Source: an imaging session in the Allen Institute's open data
# Taking turns on the run, rippling at rest: inhibitory neurons in the visual cortex of a mouse at work

A mouse spent an hour watching pictures flash at a steady pace, and the inhibitory neurons of its visual cortex handled the same flashes in two different ways. While it ran, they took turns: one group climbed through the blank between pictures, and another answered the picture itself. When it stood still, the first group went nearly quiet, and the second answered each flash with a ripple of peaks about a quarter of a second apart.

The second mode could be mistaken for a cortex that has switched off. Yet the cells still told the pictures apart, and the still mouse could still catch changes. The strongest sustained activation of the resting network came when the pictures stopped.

## The circuit and the experiment

Other work has established several families of cortical inhibitory neurons. Parvalbumin (PV) cells restrain the cell bodies of excitatory neurons, and somatostatin (SST) cells restrain their dendrites. VIP cells mainly inhibit SST cells, which inhibit them in return. Layer 1, at the surface, has its own inhibitory cells among the axons arriving from distant areas. Visual responses and sensitivity to behavioural state differ between these families and even between their subtypes (Bugeon et al., 2022, Nature).

Here all the families carried the calcium indicator jGCaMP8s, in one five-month-old male mouse. They could not be told apart, so every family name attached to a group below is a guess. The recording followed 392 cells in primary visual cortex, at eight depths from 36 to 312 µm, about 11 times a second. "Activity" means fluorescence above a cell's baseline, in percent.

The mouse was at a late training stage of a change-detection task. One of eight natural pictures appeared for 250 ms, followed by 500 ms of grey, over and over. Licking 150–750 ms after a change of picture earned water and counted as a hit. No flash was ever skipped. Five minutes of grey screen preceded and followed the task, and a 30-second film, shown ten times, closed the session. The mouse was free to run on a wheel.

Performance was modest. The mouse hit 80 of 230 changes and licked at 5 of 34 sham changes. Its hit rate was 58% in the first 20 minutes and 23% thereafter, and it earned nothing in the last three and a half minutes.

## 1. During running, two groups divide each flash cycle

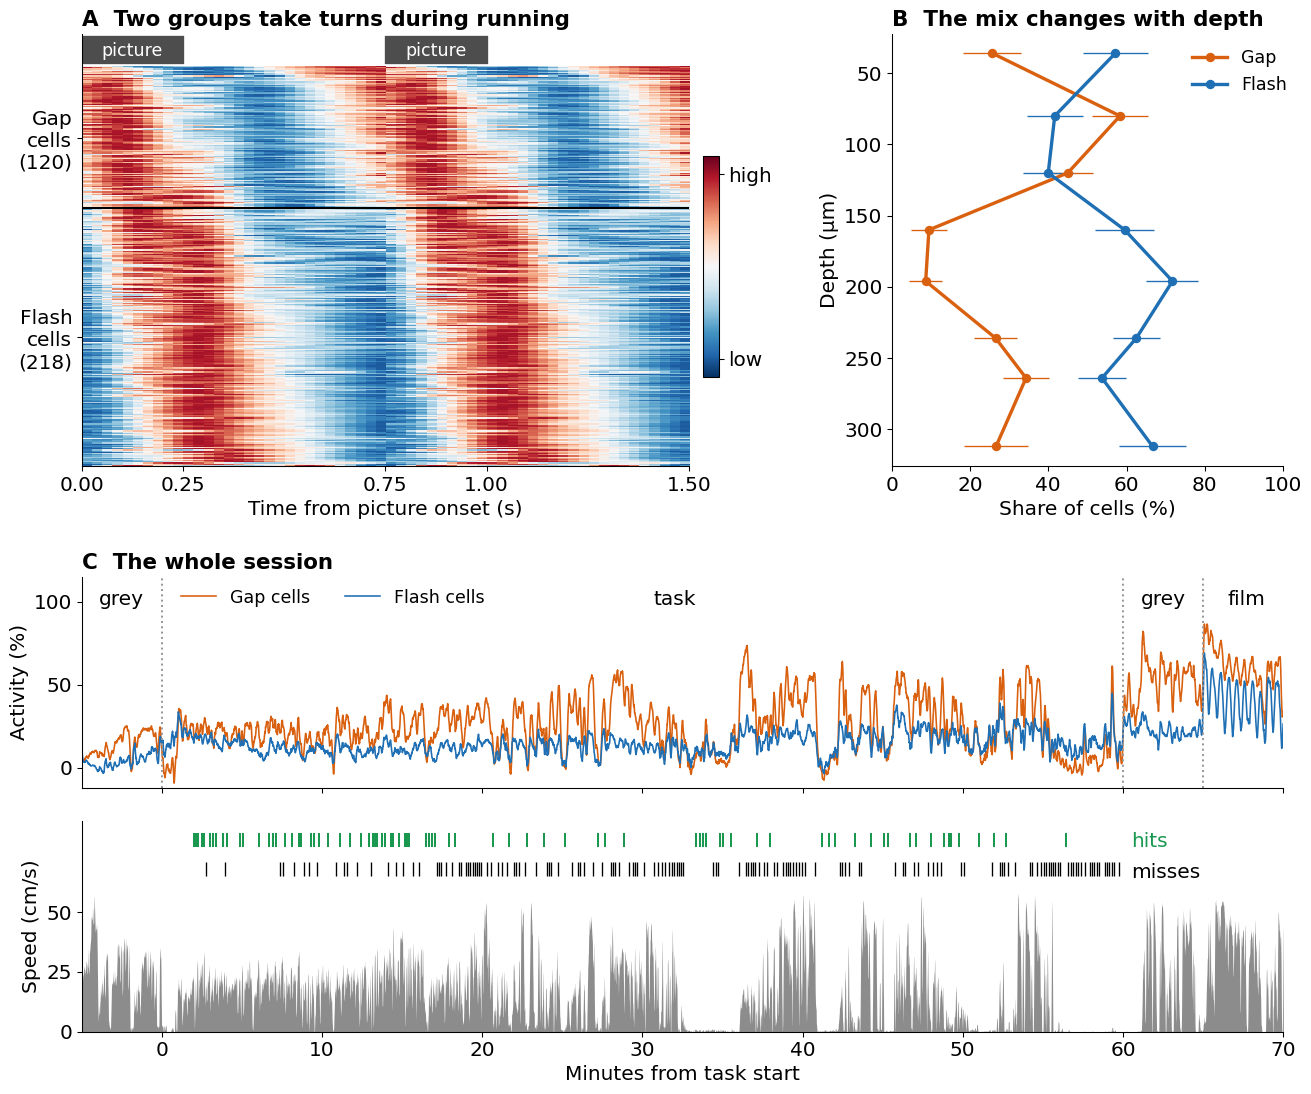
*A: each row is one cell's average cycle, drawn twice and scaled to its own swing. B: share of each group by depth. C: group activity, running and outcomes.*

While the mouse ran, 120 cells (31%) grew more active through the second half of the grey gap. These "gap cells" peaked about 80 ms after the next picture appeared, then fell. Another 218 (56%), the "flash cells", rose with the picture and as a group peaked at about 300 ms. Peak times vary within each group, so the boundary is not sharp, but each cell's behaviour was dependable. The size of its climb in the gap correlated at 0.97 between separate halves of the trials.

The mix changed with depth. Gap cells made up 51% of cells at 80–120 µm, only 9% at 160–196 µm, and 30% deeper down. Most cells in both groups were more active during running, but gap cells followed speed more closely (median correlation 0.44, against 0.20).

The mouse tended to slow at each flash and speed up in each gap, which could have produced a false climb. However, the climb kept about three quarters of its size in cycles without that speed change. It was also absent from the neuropil, the mesh of labelled fibres around the cells.

VIP cells are known to ramp up between familiar pictures in this task and to be suppressed when the picture arrives (Garrett et al., 2020, eLife). The shallow gap cells are probably of that kind. The climb need not be a prediction, because recovery from inhibition left by the previous picture would look the same.

## 2. In stillness, the climb disappears and each flash leaves a ripple

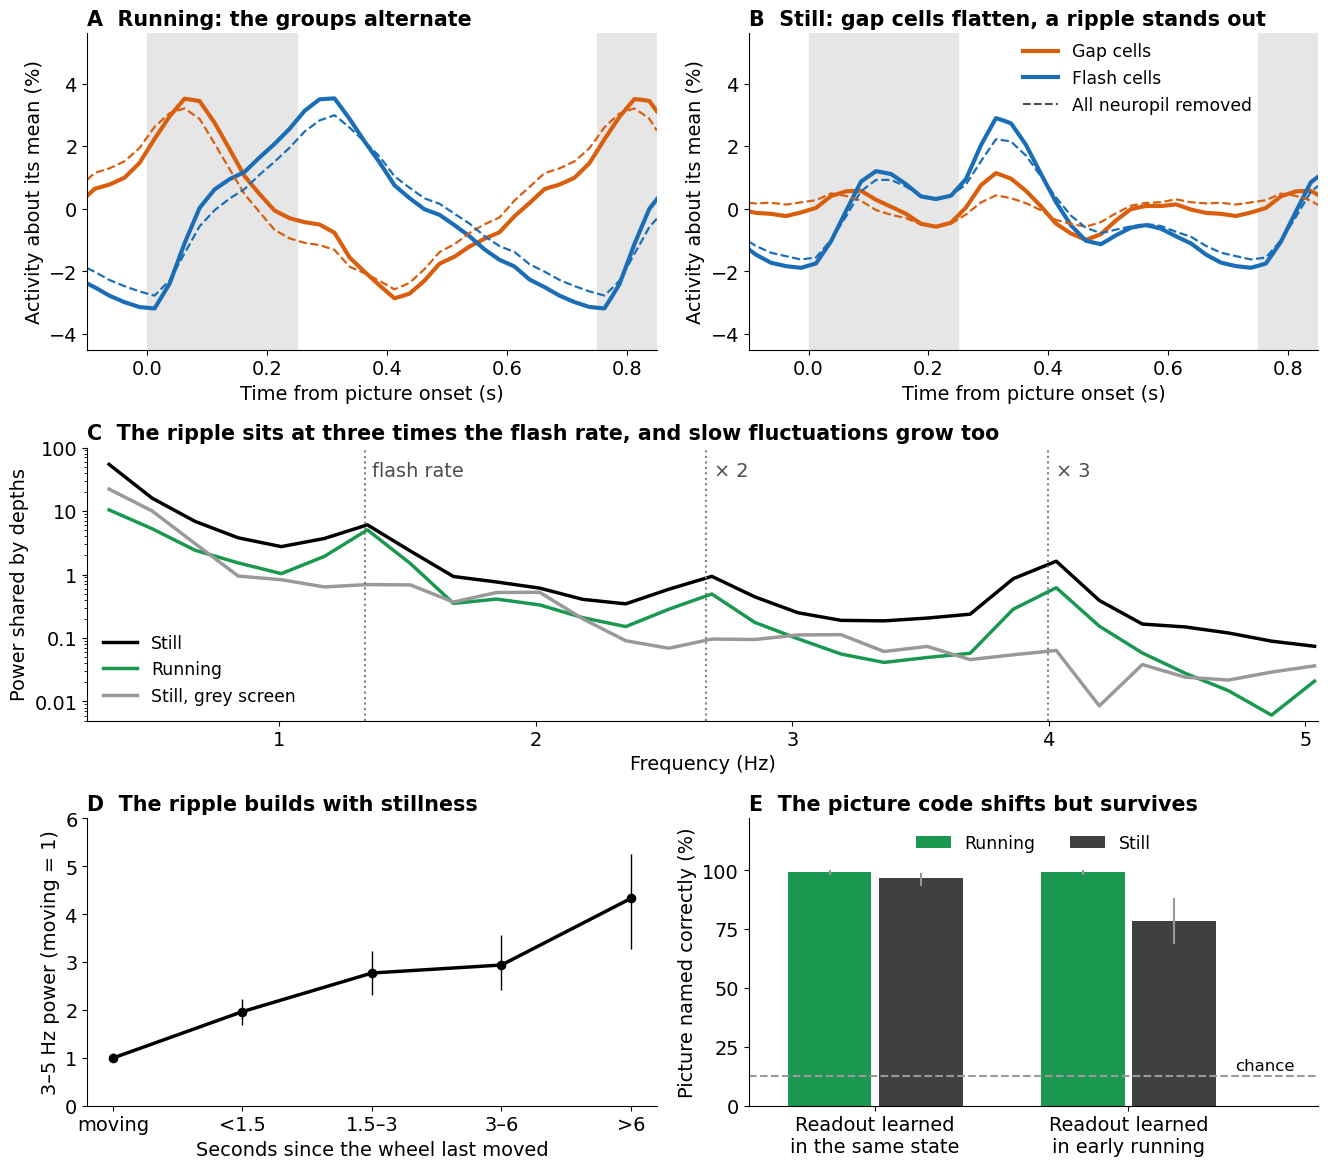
*A, B: second half of the task, with slow changes removed; grey bands mark pictures. C, D: strength of shared fluctuations. E: how well the population identifies the picture. Bars are 95% intervals.*

When the wheel stopped, gap cells lost most of their activity, falling from 45% to 5% in the second half of the task. Flash cells fell from 23% to 8%. Over the last 200 ms of the gap, gap cells climbed 2 percentage points during running and not at all in stillness. Garrett and colleagues did see VIP ramps in stationary mice, under a looser definition of stillness.

The response also changed shape. Each flash now drew peaks at about 100 and 310 ms and a small third one near 560 ms, a ripple at 4 Hz. Flash cells carried most of the change: their 4 Hz swing more than doubled. Gap cells peaked at similar times, but their 4 Hz swing was about as large as during running, merely uncovered by the loss of the climb. The neuropil rippled strongly too. Removing all of its signal left three quarters of the flash cells' ripple and about half of the gap cells'.

Fluctuations at 3–5 Hz, shared between depths, had about three times the power in stillness that they had during running, or 2.3 times without the final four minutes. Power doubled within about a second and a half of the last wheel movement. It quadrupled after six seconds, although nearly all such long pauses came at the end, as the mouse gave up. The gain was not special to this band, since fluctuations below 1 Hz grew about fourfold.

The ripple was tied to the pictures. Its frequency was exactly three times the flash rate. In a still mouse facing a grey screen, mostly in the active spell after the task, 3–5 Hz power was about one sixth of that during flashes.

The picture's onset and offset are 250 ms apart, so the first two peaks could simply be responses to those two edges. The third has no edge to explain it, and was reliable in the population average though in few single cells. Familiar stimuli are known to evoke oscillations near 5 Hz in mouse visual cortex (Gao et al., 2021, Journal of Neuroscience). One guess is that the loop between thalamus and cortex rings briefly when its background drive is low.

## 3. Picture preferences shift more with state than with time

Preferences were widespread. Early in the task, 93% of flash cells and 80% of gap cells distinguished among the eight pictures. Single preferences were weak: picture identity explained a median 4% of a cell's variation from cycle to cycle, while running, licking and reward explained 22%. Together, though, the cells were nearly unambiguous. A readout learned from running in the first 20 minutes named the repeating picture on 99% of running flashes in the last half hour. Chance is 12.5%.

The same readout scored 45% in stillness, or 77% after allowing for the general fall in activity. The picture remained legible, since a readout learned from other still periods scored 96%. The pattern had partly changed, most of all once the mouse gave up. A typical selective cell's early profile across the eight pictures correlated at 0.75 with its late running profile and at 0.39 with its late still profile. Its single favourite picture stayed the same in 48% and 23% of cases. Noisier responses in stillness account for only part of this difference.

These patterns were slow. They persisted through the grey gaps and usually needed two flashes to switch to a new picture, which may largely reflect lingering calcium. The rise caused by one flash alone identified the picture much less well, at 73% in running and 38% in stillness.

Interneurons pool input from many excitatory neighbours, so a different set of active neighbours in each state could shift their preferences. A change in gaze or pupil size could do the same, and no eye measurements were available.

## 4. Cells and legs register changes that the tongue misses

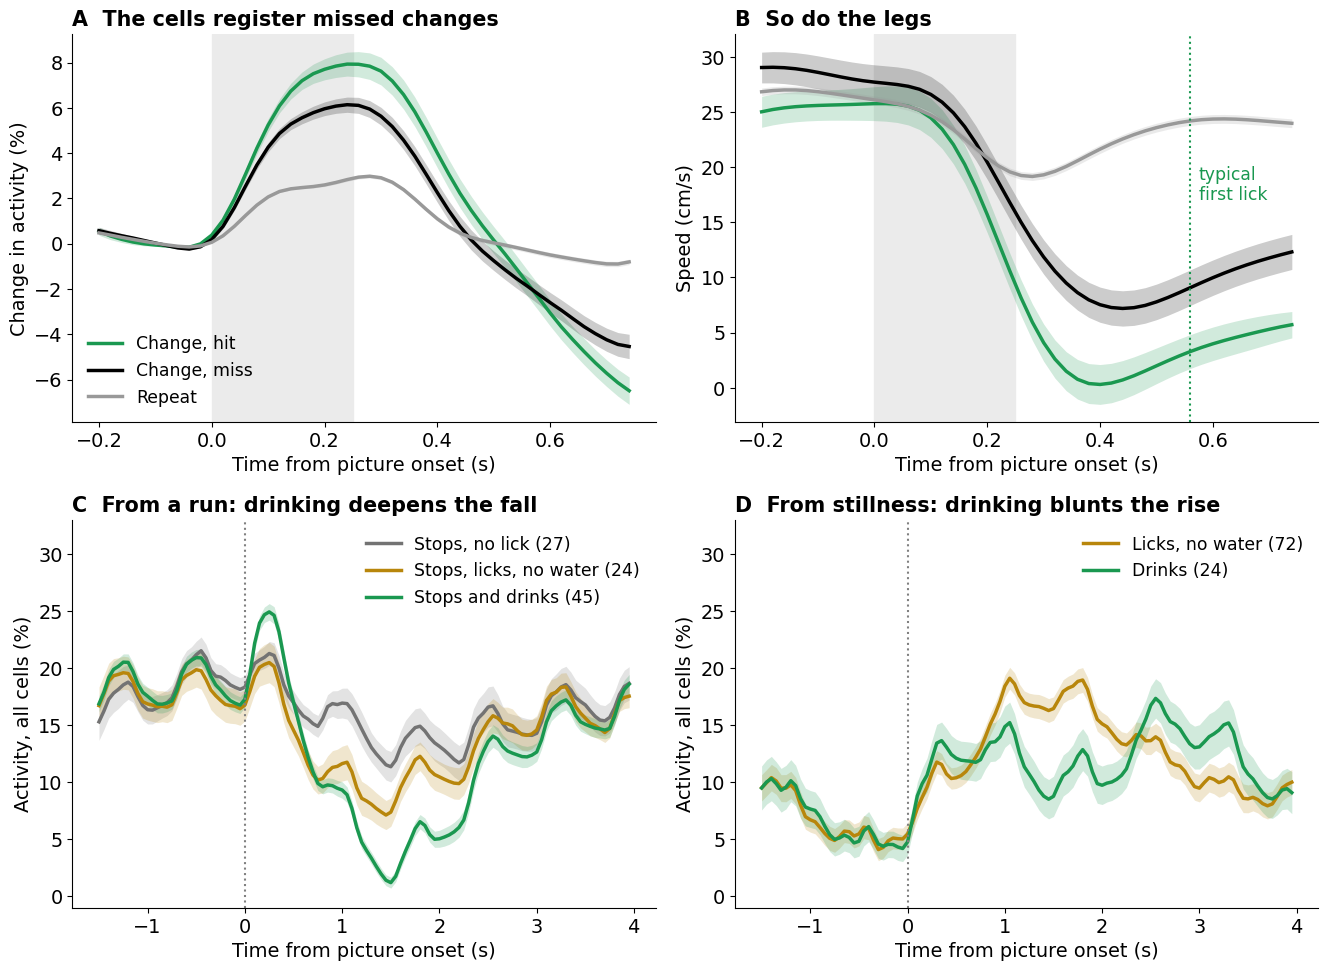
*A, B: trials on which the mouse was running. C, D: activity around stops, licks and rewards, with trial counts. Shading shows standard errors.*

A new picture roughly doubled the population response, from 2.1 to 4.6 percentage points. The response grew in 208 cells and shrank in six. Gap cells joined in, rising 2.7 points where a repeat raised them by 0.5. The likely cause is that a new picture arrives through inputs that have not yet adapted.

The cells' extra response reached half its size at about 70 ms, the mouse's extra braking reached half its size at about 290 ms, and the first lick of a hit came at a median of 560 ms.

The running mouse at least halved its speed on 72% of the changes it missed, compared with 22% of repeats. It did so even on 56% of the misses that were followed by no lick at all. On about a third of running misses, it licked just too late. The cells likewise separated changes from repeats equally well on running hits and running misses, scoring 0.95 on both, where 0.5 is chance and 1 is perfect. They still scored 0.85 after the mouse had quit.

Hits carried a somewhat larger response, 5.7 against 4.3 points, but the difference was borderline after allowing for picture, speed and time in the session. Activity before the change added nothing to a forecast of the outcome: movement, elapsed time and the previous outcome scored 0.81, and including either group's activity gave 0.80. When the mouse braked at a repeat, the cells showed no false change signal beforehand (0.52).

Running was no bar to success at first: the mouse hit 43 of 76 changes from a run in the first 20 minutes. Afterwards it hit only 5 of 69 from a run, but 24 of 60 from stillness. That need not mean it saw better when still. Counting licks up to half a second late narrows the contrast to 34% against 45%, and the still mouse also licked at repeats twice as often. The ripple was about as strong before still hits as before still misses. Many failures probably arose beyond this circuit, in the willingness or the time needed to stop and lick.

## 5. Stopping to drink quiets nearly the whole network

When the running mouse stopped for its water, mean activity fell from 20% to 5% within about a second and a half. Of the 392 cells, 343 fell reliably and one rose. Activity was back near its earlier level about three seconds after the change.

Stopping explains less than half of this. In the first half hour, 45 rewarded stops lowered activity by 15 points. At similar speeds, 27 stops without licking lowered it by 6, and 24 stops with unrewarded licks lowered it by 9.

On 24 hits that began from stillness, activity instead rose from 5% to 11%. The rise did not need water. After 72 unrewarded licks from stillness, with similar small wheel movements, activity rose further, from 5% to 18%. From either starting point, then, drinking left the network about 6 points quieter than licking in vain. Rousing to act probably lifts these cells, while the water, or the long bout of licking it brings, holds them down. Reward is reported to activate VIP cells across much of the cortex (Szadai et al., 2022, eLife), yet here gap cells fell most when the running mouse drank.

## 6. Most cells rise and fall together, and a small group does the opposite

After pictures, running, licking and reward were accounted for, one shared fluctuation still carried 28% of the remaining variation. Pairs of cells at different depths correlated at 0.22 on average, or 0.14 with all neuropil signal removed. The value was the same for cells within 50 µm of each other sideways and for cells more than 300 µm apart. That suggests a broadcast input, such as arousal, more than a local cluster.

Gap cells formed the tighter group, correlating at 0.3–0.4 with one another, depending on how fully running is allowed for, against about 0.2 among flash cells. Although the two groups alternated within a cycle, they rose and fell together across cycles (0.21). The pattern of who correlated with whom was similar in the two halves of the task (0.86) and partly persisted on the later grey screen (0.60).

Twenty-nine flash cells ran against the gap cells in the first half of the task, and 22 of them still did so in the second. Their median correlation with the gap-cell average was then −0.16, compared with +0.48 for other flash cells. All but three lay at 120–236 µm. These "contrary cells" also adapted little. A new picture raised their response only 1.2-fold, while it doubled that of other flash cells. They depended on the pictures: during running, their median activity was 22% in the late task and about zero on the grey screen.

SST cells are the natural candidates, because they exchange inhibition with VIP cells and respond to visual stimuli in a complementary way (Millman et al., 2020, eLife). Correlation alone cannot show that connection.

## 7. When the flashes ended, the network switched on

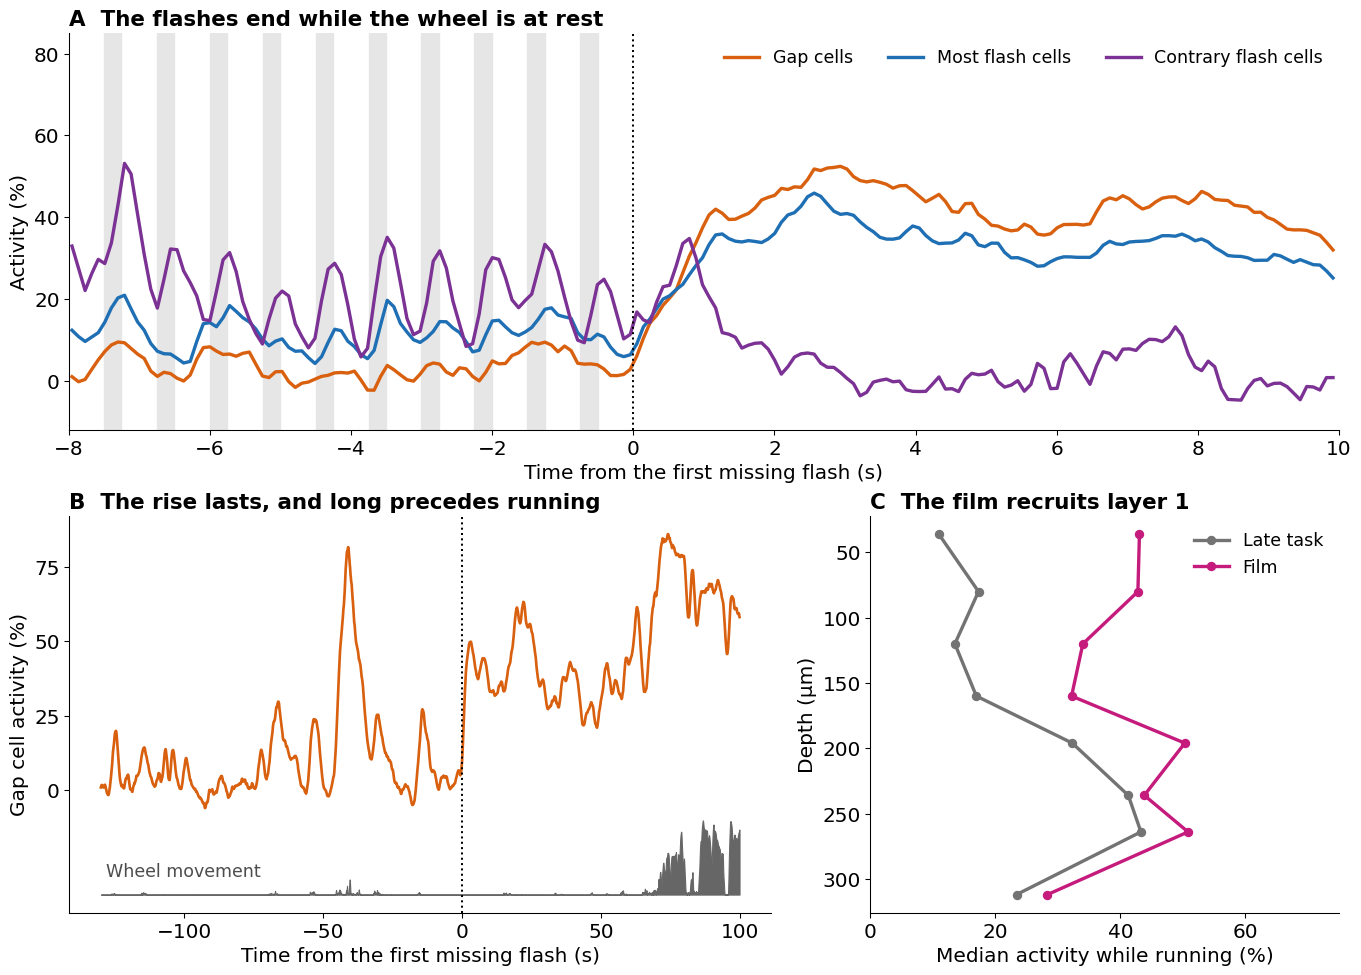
*A: the last flashes (grey bands) and the seconds that followed. B: the same event on a longer scale. C: activity by depth in the late task and during the film.*

The task happened to end with the mouse at rest, minutes after its last reward. The next flash failed to come, and within about a second the network had changed. Gap cells went from 3% activity in the preceding ten seconds to 42% in the ten seconds after the rise, close to their level during running in the task. Of the 120, 116 rose, as did 80% of ordinary flash cells. The contrary cells rose briefly and then dropped, and 25 of the 29 ended lower than they began.

The wheel did not turn during this rise, and the mouse did not run for another 70 seconds. Gap cells averaged 38% over that first minute. In no comparably still minute of the task had they exceeded 18%.

This happened only once. A spontaneous burst about 40 seconds earlier, accompanied by a twitch of the wheel, was even taller, though it faded quickly. The end of the flashes may simply have roused the mouse. Alternatively, repeated pictures may have been holding the gap cells down through the contrary cells. This would fit the continued ramping of VIP cells when a flash is omitted (Garrett et al., 2020). Against the simplest version, the contrary cells fell only after the gap cells had begun to rise. Either way, gap cells can be highly active without locomotion.

## 8. The film recruits the shallowest cells most

The 35 cells at 36 µm, in layer 1, were the least tied to running (median correlation 0.10) and among the quietest late in the task. At similar running speeds, their median activity was 11% in the late task, 10% on the grey screen and roughly 40% during the film, with wide differences between cells. Cells at 80–160 µm about doubled their activity, while those deeper than 180 µm went only from 35% to 41%.

The layer 1 response faded from 61% on the first showing to 29% on the fifth, even though the mouse was running faster by then. Deeper cells faded too, and not reliably less. Continuous motion may engage the long-range inputs to layer 1 better than well-known still pictures do. Motion, new content and continuous stimulation all arrived together, so their contributions cannot be separated.

## How far this goes

These results describe one patch of cortex in one mouse on one day, so they cannot show what training changed. Fluorescence drifted upward by 10–20% during the task, which is why running and stillness were compared within the same period where possible. No measure of arousal was available, and it may underlie the two modes, the shared fluctuation and the final surge alike. Within those limits, how active these inhibitory cells were, when in the cycle they were active, and in part which pictures they favoured all varied with behavioural state. Their signal that the picture had changed was present in both modes.

